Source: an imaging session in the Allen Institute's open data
# Inhibition that lasts while the picture stands still

Responses to an unchanging picture are expected to fade, and many inhibitory neurons are thought to be undiscriminating. In the primary visual cortex of this mouse, a quarter of the active interneurons defied both expectations. Each favoured one of four stationary gratings, and most distinguished it even from the same grating turned upside down. They stayed active while that grating remained, so that their calcium signal climbed for about six seconds and was still high at twenty.

These cells were part of a sequence that followed changes of picture. Over half of the interneurons gave a brief burst, whether or not the mouse answered the change. The selective cells then took over, while a smaller set rose during long waits, mainly when the mouse was running. Underneath, the population kept a faint record of the picture that had gone.

## The circuit and the experiment

Inhibitory interneurons control how strongly and for how long the cortex responds to its input. Parvalbumin (PV) cells inhibit the cell bodies of excitatory neurons, and somatostatin (SST) cells inhibit their dendrites. VIP cells mainly inhibit other interneurons, and layer 1 has further types of its own. Here the calcium indicator jGCaMP8s was genetically targeted to all inhibitory types together, so any assignment of a cell to a type is a guess. Bright, bushy structures resembling astrocytes were also labelled, so the targeting may have been imperfect and some of the cells may not be inhibitory.

Eight planes, each 400 µm wide and lying 50 to 301 µm below the surface, were imaged about 11 times a second for an hour. Of 931 detected cell bodies, 606 had clear activity and were not suspected duplicates. Activity is given as ΔF/F, the percentage by which a cell's fluorescence exceeds its baseline. Differences are in percentage points.

The mouse, a six-month-old male free to run on a disc, was at the first operant stage of a change-detection task. In this protocol a stationary striped grating fills the screen and switches orientation with no blank in between, and a prompt lick earns water (Garrett et al., eLife 2020, PMC7043888). There were 317 changes, a median of 8.8 s apart and at most 51 s. The four gratings formed two pairs of twins, 0° with 180° and 90° with 270°, and every change went from one pair to the other. Twins share an orientation. They presumably differ in where the light and dark bars fall, although the images were not available to check.

The logged changes lagged both the automatic rewards and the cortical response by about a second, and all times here are corrected for that.

The mouse already knew the rule. In the first 23 minutes it answered 101 of 102 changes, not counting those with free water. Then it largely gave up and answered only 37 of the remaining 200. The same cells can therefore be compared during good and poor performance.

## Four groups of interneurons take turns

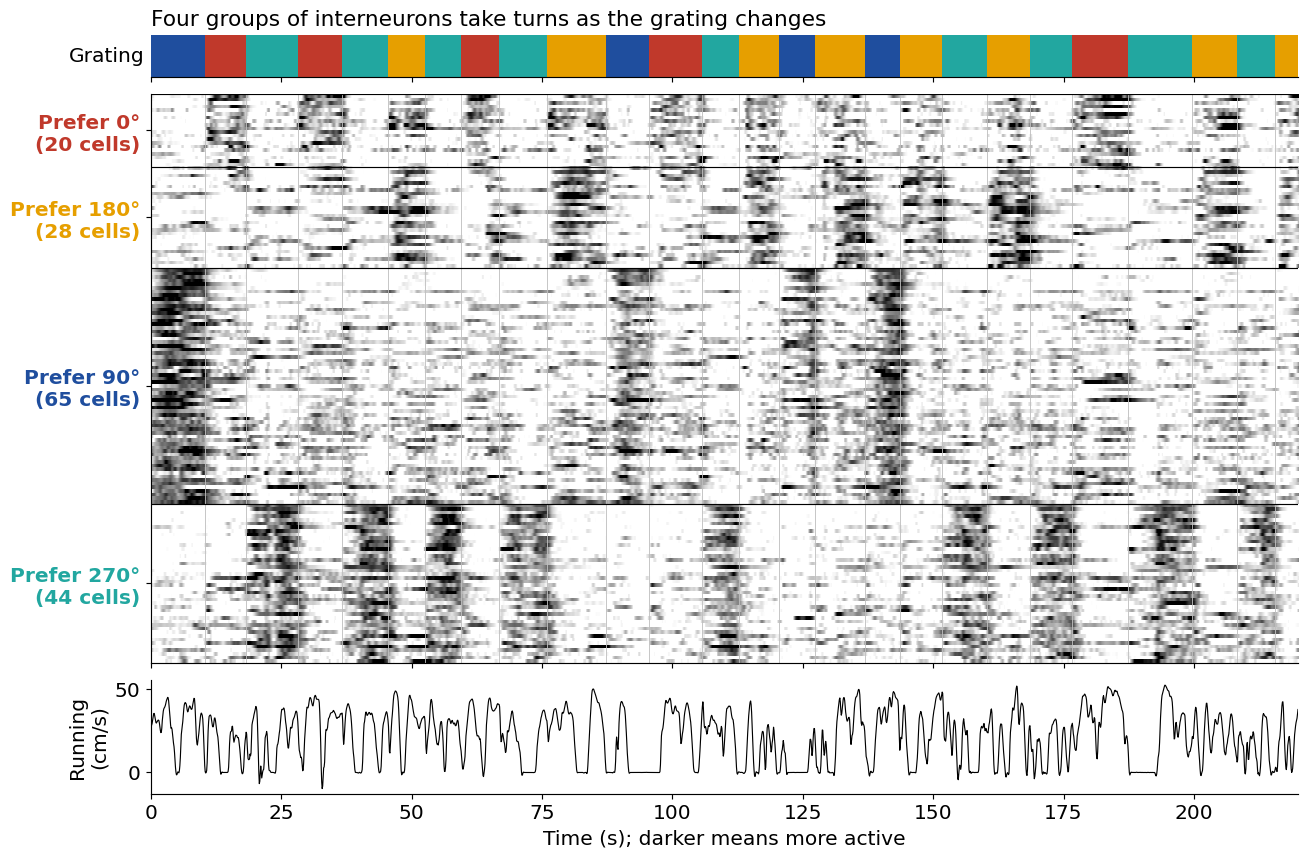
Each row above is one cell, followed through about two dozen gratings. At each change one group goes quiet and another comes on. Between 4 and 6.5 s after a change, 90% of all cells had some measurable preference among the gratings. In 157 cells (26%) the grating explained more than a quarter of the variation from one presentation to the next, a level no cell reached with shuffled labels. I call these the selective cells. Twenty preferred 0°, 28 preferred 180°, 65 preferred 90° and 44 preferred 270°.

Orientation alone did not account for their preferences. On trials not used to choose them, cells preferring 90° or 270° reached 61% ΔF/F for their own grating, 11% for its twin and 12% for the other orientation. To these cells the twin was, on average, no better than a grating at right angles. Cells preferring 0° or 180° were less strict, at 57%, 26% and 10%.

The population identified the grating on 97% of held-out presentations, whereas running and licking identified it at chance (26%). The cells did not borrow their selectivity from the surrounding mesh of fibres, which differed by less than 2 points between preferred grating and twin.

Selective cells made up 7% of cells down to 130 µm and 33% from 170 µm downward, and there were none at 50 µm (panel D of the next figure). The gap was wider still among the cells with the cleanest signals. Across the cortical surface the groups were intermingled. Cells within 50 µm of each other agreed on 90° versus 270° in 54% of pairs, and distant cells in 52%.

PV cells are known to be broadly tuned, yet they are most strongly coupled to excitatory cells that share their preferences (Neuron, PMC7618320). A likely explanation here is that each group is driven by excitatory cells needing light or dark at a particular place. Some may simply report local brightness, which four gratings cannot rule out. Either way, if the twins differ as presumed, inhibition in the deeper planes retains information about position that indiscriminate pooling of neighbours would tend to erase.

## The selective cells keep going for tens of seconds

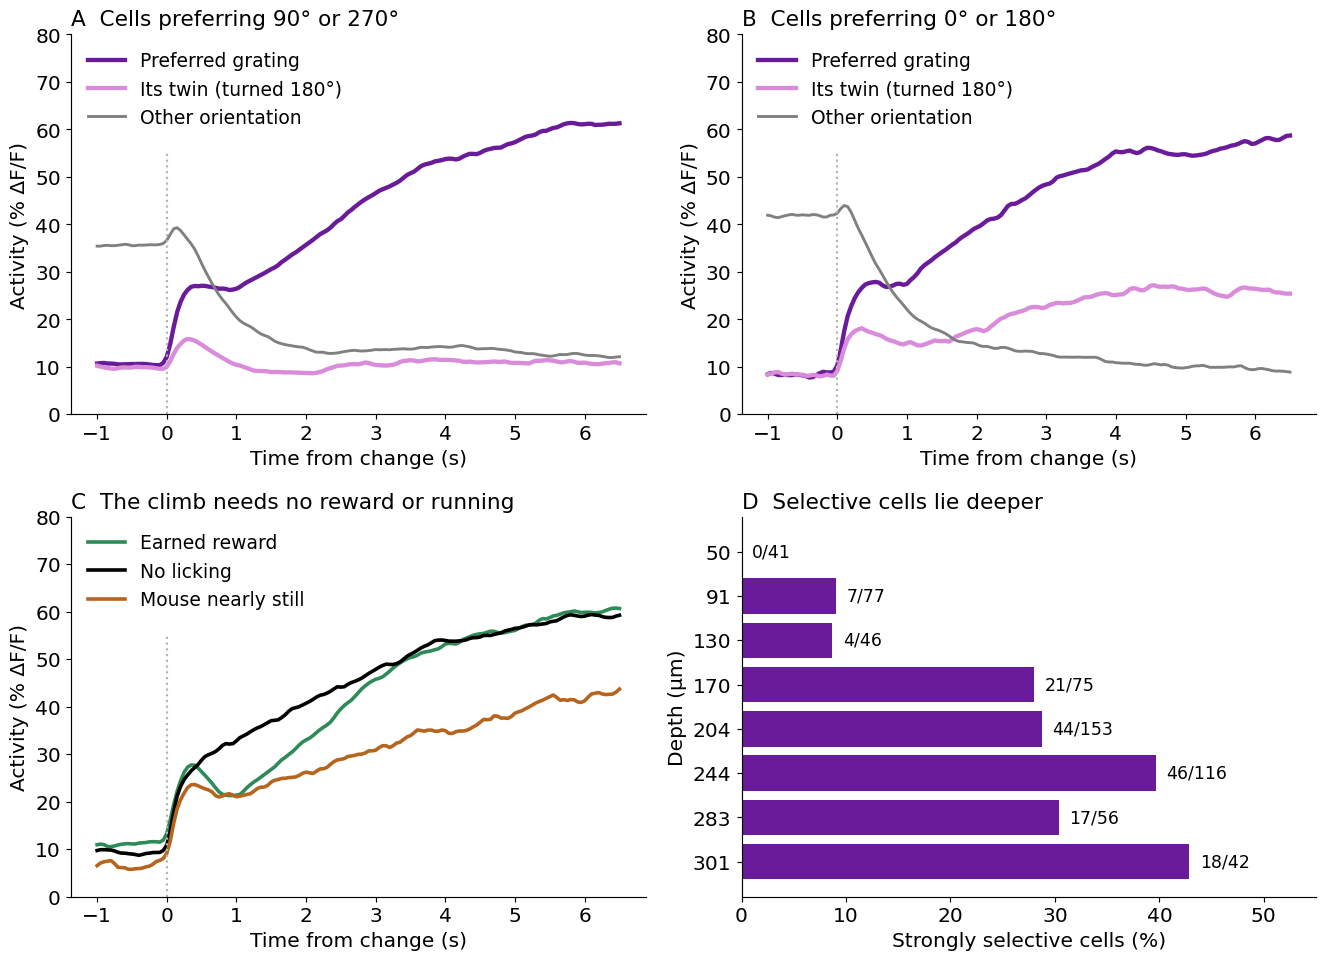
When their grating appeared, selective cells jumped from 10% to 26% ΔF/F within half a second, hesitated, and then climbed to 60% by 6 s (panels A and B). The median cell took about 2 s to pass halfway for good, and only 18% did so within half a second. In the 32 presentations lasting over 20 s, activity was 58% at 6 s and 67% at 18 to 20 s. Switching off was quicker, with half the signal gone 0.8 s after the grating left.

Drinking delayed the climb but did not cause it (panel C). The average response reached halfway at 2.2 s after an earned reward and at 1.1 s on trials without any lick, and both ended near 60%. With the mouse nearly still, the cells climbed to 42%.

Calcium accumulates, so even steady firing would make fluorescence climb. Allowing for that, the cells appear to fire a sharp opening burst and later settle at roughly 70 to 90% of that rate. In between came a lull at about 1 s, which was pronounced when the mouse braked to drink. After a reward, estimated firing recovered from it by a factor of 1.8 to 2.5, depending on how the slowness of calcium is allowed for. The factor was 1.4 to 1.8 with the mouse nearly still, and only 1.0 to 1.4 across trials without licks. The firm result is that these cells sustain their activity for tens of seconds, and any build-up of their own is modest. They were chosen for their late selectivity, so this describes a subset and not every interneuron.

Other work found that PV and VIP cells grow more responsive during 10 s of a drifting grating, while most SST cells decline (Nature Communications 2022, PMC8873261). The persistence seen here is tied to one particular stationary image. It probably reflects continuing excitatory drive, perhaps helped by synapses that strengthen with use or by the waning of inhibition recruited by the change. My guess is that it helps suppress the excitatory response to whatever has been in view for a while, but the excitatory population was not imaged.

## Preferences last the hour, but one pair of twins sometimes swaps

Judged on the first 20 minutes alone, 255 cells met the selectivity criterion. Of these, 83% had the same favourite grating in the last 20 minutes, against 29% by chance. Fully 97% kept the same orientation. Over that interval the mouse went from answering 99% of changes to 11%, so the preferences do not depend on doing the task.

The lapses were lopsided. About nine in ten cells preferring 90° or 270° kept their favourite, against two thirds of those preferring 0° or 180°. Activity patterns from the first 20 minutes identified all 53 late presentations of 90° and 270°, but only 39 of 52 presentations of 0° and 180°. Every error was a confusion of twins. In 19 of 158 presentations of 0° or 180°, the population clearly took on the twin's pattern for at least a second. In nine of these it showed both patterns in turn while the screen stayed the same. This never happened in 158 presentations of 90° or 270°.

Eye movements offer a simple explanation. Head-fixed mice move their eyes mainly horizontally (Current Biology 2020, PMC7284311). If 0° and 180° are the vertical gratings, as is conventional, a sideways shift would put a dark bar where a light one had been, while leaving horizontal bars unchanged. The cells would then be faithfully reporting a retinal image that had moved. Eye position was not available, so this remains a hypothesis.

## The opening burst survives when the mouse stops answering

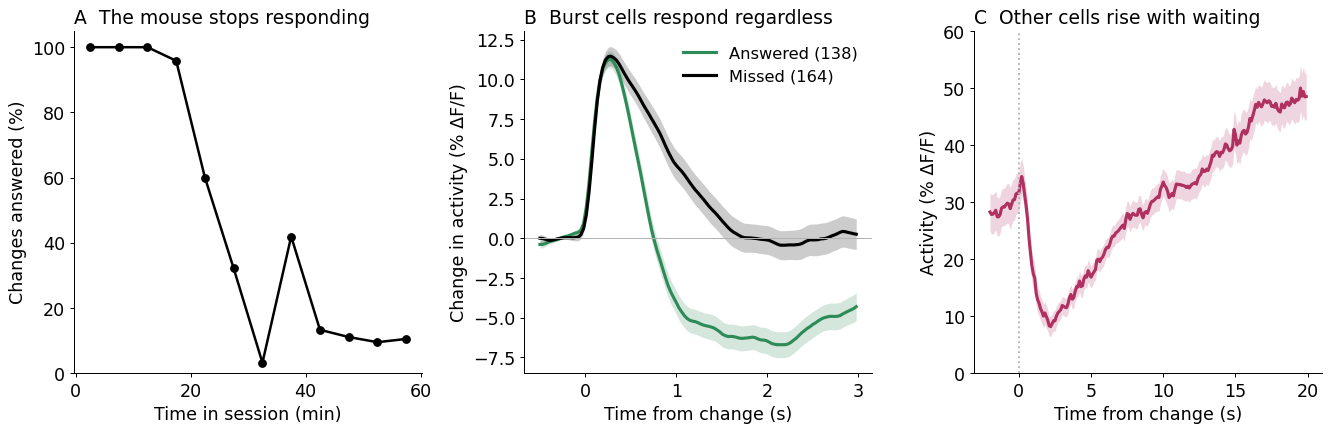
In the first half second after a change, 339 cells (56%) increased their activity and 83 (14%) decreased it. The burst peaked at about 0.3 s and was most widespread in the two deepest planes, where it involved about three quarters of the cells. It was much less choosy than the later activity. Of the bursting cells, 78% rose for all four gratings, although together they already distinguished 90° from 270° on 97% of trials.

The collapse of the mouse's performance (panel A) left the burst intact (panel B). It averaged 9.8 points on answered changes and 10.0 on missed ones. Misses came mostly late in the hour, but the result held between minutes 20 and 40, when both outcomes were common (12.1 versus 11.0 points, not a reliable difference). The burst also did not grow with the time spent viewing the previous grating.

Missed changes did not all go unnoticed. On the 69 misses that found the mouse running, it slowed on average from 28 to 17 cm/s within 0.4 s and then sped up again. The burst did not depend on this stumble, since it still reached 7 points when the mouse stood still.

The two outcomes diverged afterwards. Between 1 and 2.5 s, the whole population fell 7.8 points below its earlier level on answered trials and only 1.0 point on misses. This looks like a reward signal, but the mouse also braked to drink, and answered changes tended to follow longer waits. Accounting for both reduced the difference to 2.6 points.

The burst is probably feedforward and local feedback inhibition, recruited by the volley of excitation that a new image produces. Since it arrives at full size on misses, and the mouse still breaks stride, the failure to lick probably arises beyond this circuit, perhaps because the mouse was less thirsty.

## Roughly a tenth of the cells rise with waiting

A separate set of 58 cells (10%), with weak grating preferences, kept rising after the selective cells had levelled off, even with running and licking accounted for. Another 28 cells declined over the same period. On held-out long presentations, rising cells went from 10% ΔF/F at about 2 s to 19% at 5 s, 35% at 11 to 14 s and 48% at 17 to 20 s (panel C), and then rose no further. They rose under all four gratings, and in 49 of the 58 presentations that lasted over 14 s. The smooth ramp is an average, and in single waits the rise was irregular and came at varying times. The next change reset the cells within about 2 s, whether or not the mouse answered it.

Such a ramp invites the reading that the cells anticipate reward, and this session cannot settle that. The rise from about 5 s to about 12 s was 16 points while the mouse was performing well and 16 points afterwards. For a given wait and running speed, its height did not predict success, and it was unrelated to reaction time. But premature licks postpone the change in this task, so long waits were mostly those in which the mouse licked. Even after performance collapsed, 25 of the 29 long waits contained premature licks, at about three times the earlier rate.

The ramp persisted at moments well away from any lick, but it did seem to need an active animal. It was clear during steady running and all but absent in four of the five long waits spent mostly at rest. Arousal could contribute.

VIP cells are known to ramp up between familiar images and to be suppressed when one appears (PMC7043888), so they are natural candidates. These cells, however, were no more common near the surface than deeper down. Work in passive mice attributes cortical ramps to relaxation from the last stimulus and not to prediction of the next (Science Advances 2026, PMC13496207). Slow release from inhibition, uncovering a drive related to running, would fit this session too.

The largest population response of the hour came when the final grating went off. Activity reached 70% ΔF/F over five seconds, against a session mean of 20% and a previous best of 52%, even though the mouse was coming to a stop. About four in five cells increased, so the surge was not peculiar to the rising cells. The blank screen before the first grating produced nothing similar. This could be a rebound from an hour of patterned input, but it happened only once, and surprise or stray screen light may have added to it.

## The previous grating leaves a trace

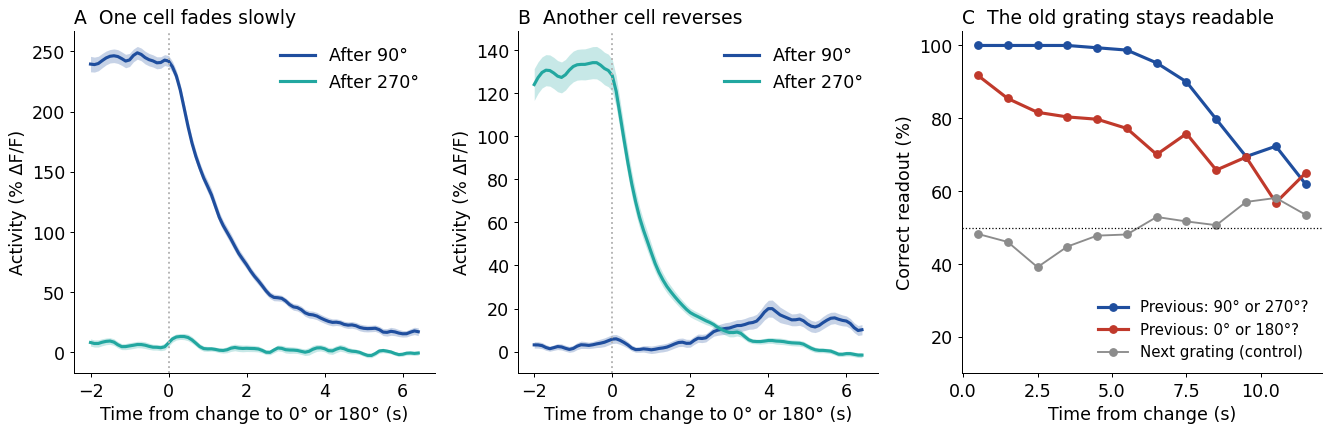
Between 4 and 6.5 s into a new grating, the population still revealed which twin had come before. It distinguished a previous 90° from a previous 270° on all 158 held-out trials, and a previous 0° from 180° on 82%. Mismatched labels never scored above 62%, and running and licking scored at chance. The stronger trace was still 90% readable at 7 to 8 s. It fell to 62% by 11 to 12 s, where few trials remain (panel C). The grating yet to come was, as expected, unreadable.

Leftover calcium could explain part of this, as in the cell in panel A. But among 81 cells that distinguished 90° from 270° both during the grating and seconds after it, 35 reversed sign, like the cell in panel B. They were now less active after the grating that had driven them more. About nine in ten reversals found in half of the trials recurred in the other half. A decaying calcium signal cannot cross over in this way.

The trace was small and scattered, typically about 11 points in an affected cell. Because its sign varied, it averaged nearly zero across the selective groups by 4 s. Nor did a group's plateau depend detectably on whether its grating had also been shown two presentations earlier.

The reversal probably reflects adaptation, either in these cells or upstream. If twins exchange light and dark bars, the negative afterimage of one would resemble the other, so the retina is a plausible source. Nothing here suggests that the mouse used the trace as a memory.

## Running lifts most of the cells

Once a grating had been present for 3 s, running raised activity in 406 cells (67%) and lowered it in 30 (5%). The effect was largest at 244 µm, about twice that in the four upper planes. Selective cells went from 48% ΔF/F at rest to 71% during running when their own grating was up, and from 7% to 16% under the others. Running thus added most to cells that were already driven, and it left the identity of the active group clear.

This is broader than the simple scheme in which running excites VIP cells and thereby silences SST cells. It agrees with the finding that SST cells also increase their responses during running when the stimulus is large (Neuron 2018, PMC5946730). Stronger excitatory drive and neuromodulators released during movement are the likely causes.

## What this session adds

In this mouse, interneuron activity during a motionless scene was neither uniform nor fleeting. Overlapping sets of cells signalled that the image had changed, which image was present, which had preceded it and, loosely, how long it had been there. The burst and the preferences survived both the collapse of performance and periods of rest, which points to a sensory origin for them. The ramp was reset by each new image but was entangled with the animal's own activity. Protocols that flash images for a fraction of a second would capture the burst and miss most of the rest.

One session cannot show whether training built these responses or whether an untrained cortex already has them. The molecular identity of the selective cells is also unknown, and it is the fact most needed to tell where their sustained inhibition goes.

